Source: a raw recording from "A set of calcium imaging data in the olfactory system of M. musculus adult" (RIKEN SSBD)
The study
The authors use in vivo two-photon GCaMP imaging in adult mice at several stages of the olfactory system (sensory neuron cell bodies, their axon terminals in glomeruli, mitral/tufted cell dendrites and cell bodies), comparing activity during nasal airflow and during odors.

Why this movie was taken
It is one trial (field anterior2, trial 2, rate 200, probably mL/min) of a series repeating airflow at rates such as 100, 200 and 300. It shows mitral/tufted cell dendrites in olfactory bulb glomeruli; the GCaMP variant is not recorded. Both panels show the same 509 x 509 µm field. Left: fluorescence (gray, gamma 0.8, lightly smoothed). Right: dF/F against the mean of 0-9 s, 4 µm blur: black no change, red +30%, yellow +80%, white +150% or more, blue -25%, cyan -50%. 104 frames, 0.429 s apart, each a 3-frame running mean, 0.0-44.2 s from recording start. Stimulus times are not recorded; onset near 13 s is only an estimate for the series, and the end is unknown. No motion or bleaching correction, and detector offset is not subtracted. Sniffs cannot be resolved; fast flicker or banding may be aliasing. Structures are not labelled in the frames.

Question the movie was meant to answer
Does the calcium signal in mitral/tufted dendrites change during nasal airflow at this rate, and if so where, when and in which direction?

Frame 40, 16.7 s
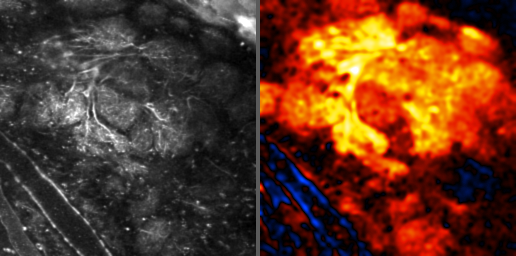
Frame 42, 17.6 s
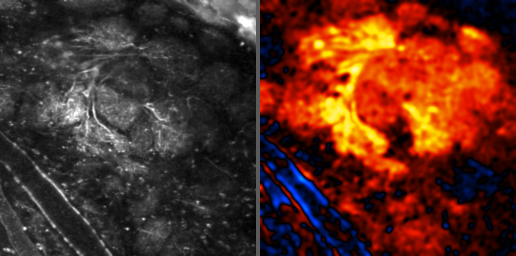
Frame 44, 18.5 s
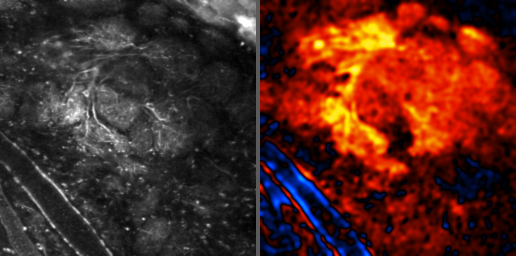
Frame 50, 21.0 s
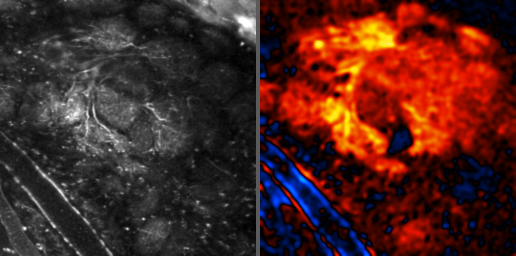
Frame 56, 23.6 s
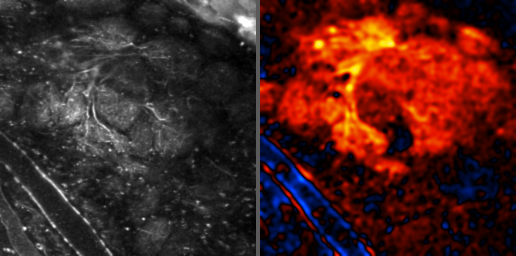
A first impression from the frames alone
A probable OFF cell: a non-responding hole during airflow becomes the brightest body in the field afterwards. Seen: from 16.3 to about 24 s one of the dark holes beside the strongly raised trunks stays near baseline although the surrounding tufts are up by tens of percent. By eye it lies at the same place, within a few micrometres, as the second cell, which appears at 24.9-25.7 s, reaches about 80-100% near 28 s and fades by about 35 s. The notes did not link the two. Inference: this cell receives little excitation or is actively inhibited during airflow, and fires on release or rebound. Staying near zero amid bright neuropil is notable because out-of-focus light should raise it. A bright resting soma with little added signal, or a small vessel overlapping the cell, could also look like a hole. Some juxtaglomerular cells are known to respond at odor offset (PMC3578271); an airflow-off cell would be a mechanosensory counterpart.

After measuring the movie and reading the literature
A neuron that lights up when airflow stops
In a mouse's olfactory bulb, one cell stayed close to its resting calcium level for most of a period of nasal airflow while its neighbours were active, then lit up strongly for about 5 seconds after their response ended, in all five recordings opened at the two higher flow rates but not clearly in the one opened at the lowest rate.

Two things cannot be settled here. Every trial opened appears to use the same airflow duration, so a fixed delay of about 12 s is not excluded, and the measurements do not consistently support inhibition during airflow.

What is seen: one cell beside the apical trunks, in one field. Most dendrites in this field brighten at about 13.7 s and fall together near 24 s. This cell is visible at rest, about 13 µm across. After a brief, mostly diffuse rise at onset, its signal at 18-23.5 s is within -1 to +7% of rest while the dendrites around it stay raised, so it appears as a hole in the dF/F map. It then rises, peaks at 28.7 s at about +154%, and is nearly back to rest after 38 s. Hole and late cell coincide within about 3 µm, confirming the first reader's link.

The late rise is present in 5 of 6 trials: 4 of 4 at rate 200 and 1 of 1 at 300, with peaks of +103 to +160%. Its soma-shaped component is 0.78-1.13 in those trials, against at most 0.36 at 400 placebo sites. In the single rate-100 trial it is 0.10, within placebo, but that plane is different and the soma dimmer, so rate dependence is untested. The running mean, gamma or clipping could blur timing or amplitude, not create this.

What goes against the stronger reading: a bright resting spot nearby makes an equally dark hole and never turns on, so a hole is not evidence of suppression. Annulus subtraction gives a sustained decrease of 3-14% in the five higher-rate trials, none at 100, yet the soma-shape fit is slightly positive in 6 of 6, and at rate 300 the raw trace is slightly above its baseline range. Inhibition with rebound is therefore only a possibility, about 30%. The central glomerulus is also mildly raised late, so excitation by resumed breathing or residual odour is a live alternative. A neighbouring cell fires at onset and again at 24.9-25.3 s in five trials, which favours an offset trigger.

Nearest opened paper: PMC3578271 describes odour OFF cells, inhibited cells and rebound spiking in the same layer. Odour-OFF responses in mitral/tufted dendrites are in PMC13066794, and clean-air suppression in superficial tufted cells in PMC6597857. What is left as new is one cell responding after airflow presumed odourless. The likely source paper and Wu 2017 could not be read, so absence from print is not established. I rate it a solid, repeatable single-cell case of a known kind.

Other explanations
1. Long-latency ON response locked to onset, about 12 s late: about 12%. Not excluded, one duration only. Against: neighbour B's second peak at the fall of the surround.
2. Hole caused only by a bright resting soma diluting added light: true for percent dF/F, as the spot at y=94, x=76 shows. It does not explain the late rise.
3. Resumed breathing or residual odour after flow stops, giving late excitation rather than release from inhibition: about 20% (part of the 75% 'offset or its aftermath'). The central glomerulus is raised at 27-33 s (+0.044 to +0.098 at 200 and 300; +0.015 at 100), in parallel with cell A. No breathing trace, so untested.
4. Astrocyte with delayed calcium: about 5%. Astrocyte responses to 10 s odours are cited in PMC3578271. Against: compact soma, tight repeatability, M/T-labelled preparation (label specificity not recorded).
5. Motion, focus, vessel, bleaching or image processing: under 3%. Drift at most 0.5 px (about 1 µm), resting soma visible, placebo sites do not show it.

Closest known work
Nearest, PMC3578271 (opened): mouse juxtaglomerular cells in vivo, 3% of 1073 odour responders were OFF cells, verified with three durations; 12% inhibited, of which 4 of 7 recorded rebounded. Same: layer, post-stimulus calcium rise. Differs: odour pulses of typically 2 s; airflow alone not described in the passages read. Left as new: the same type of response to presumed odourless airflow, in one cell, without their duration test.
PMC13066794 (opened): odour OFF responses in mouse M/T glomerular dendrites; release of inhibition suggested. Differs: odour in a constant airstream, glomerular units rather than somata.
PMC6597857 (opened): suppression in 21 of 231 superficial tufted cells, some of it by clean-air inhalation; 22 of 231 excited by clean air. Differs: single inhalations, no post-flow burst in passages read.
PMC3027679 (opened): rat M/T units under deodorised air at several rates; no offset cell in passages read.
PMC6397952 (opened): M/T cells selective for concentration increments or decrements at constant flow.
PMC12506969 (opened): airflow discrimination, population interneuron calcium.
Not openable: Wu et al. 2017 (PMC6596515), the main unread risk together with Iwata 2017.

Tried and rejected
Drift (at most 0.5 px). Vessel (soma visible at rest). Saturation (0-5 pixels, lowers the peak only). Bright-spot control: a hole alone is not diagnostic. Inhibition: annulus subtraction and soma-shape fit disagree in sign, so not claimed. Placebo sites (400): late rise survives, onset and sustained components do not stand out. Field search: no comparable OFF body; largest other late peak per trial 0.10-0.19, mostly in structures also raised during flow. Rate effect: confounded by focus in 100_2.
Processing: the frames are single-plane, not projections. A 3-frame running mean can shift timing by about 0.4 s and smooth the rise; unsubtracted detector offset and clipping make percent changes too small. None of these can create a soma-shaped rise seconds later. The four-trial average was used only for field maps and the fit template; the effect is in each higher-rate trial separately. The template includes the four 200 trials, so 300_3 (1.11) is the independent check.

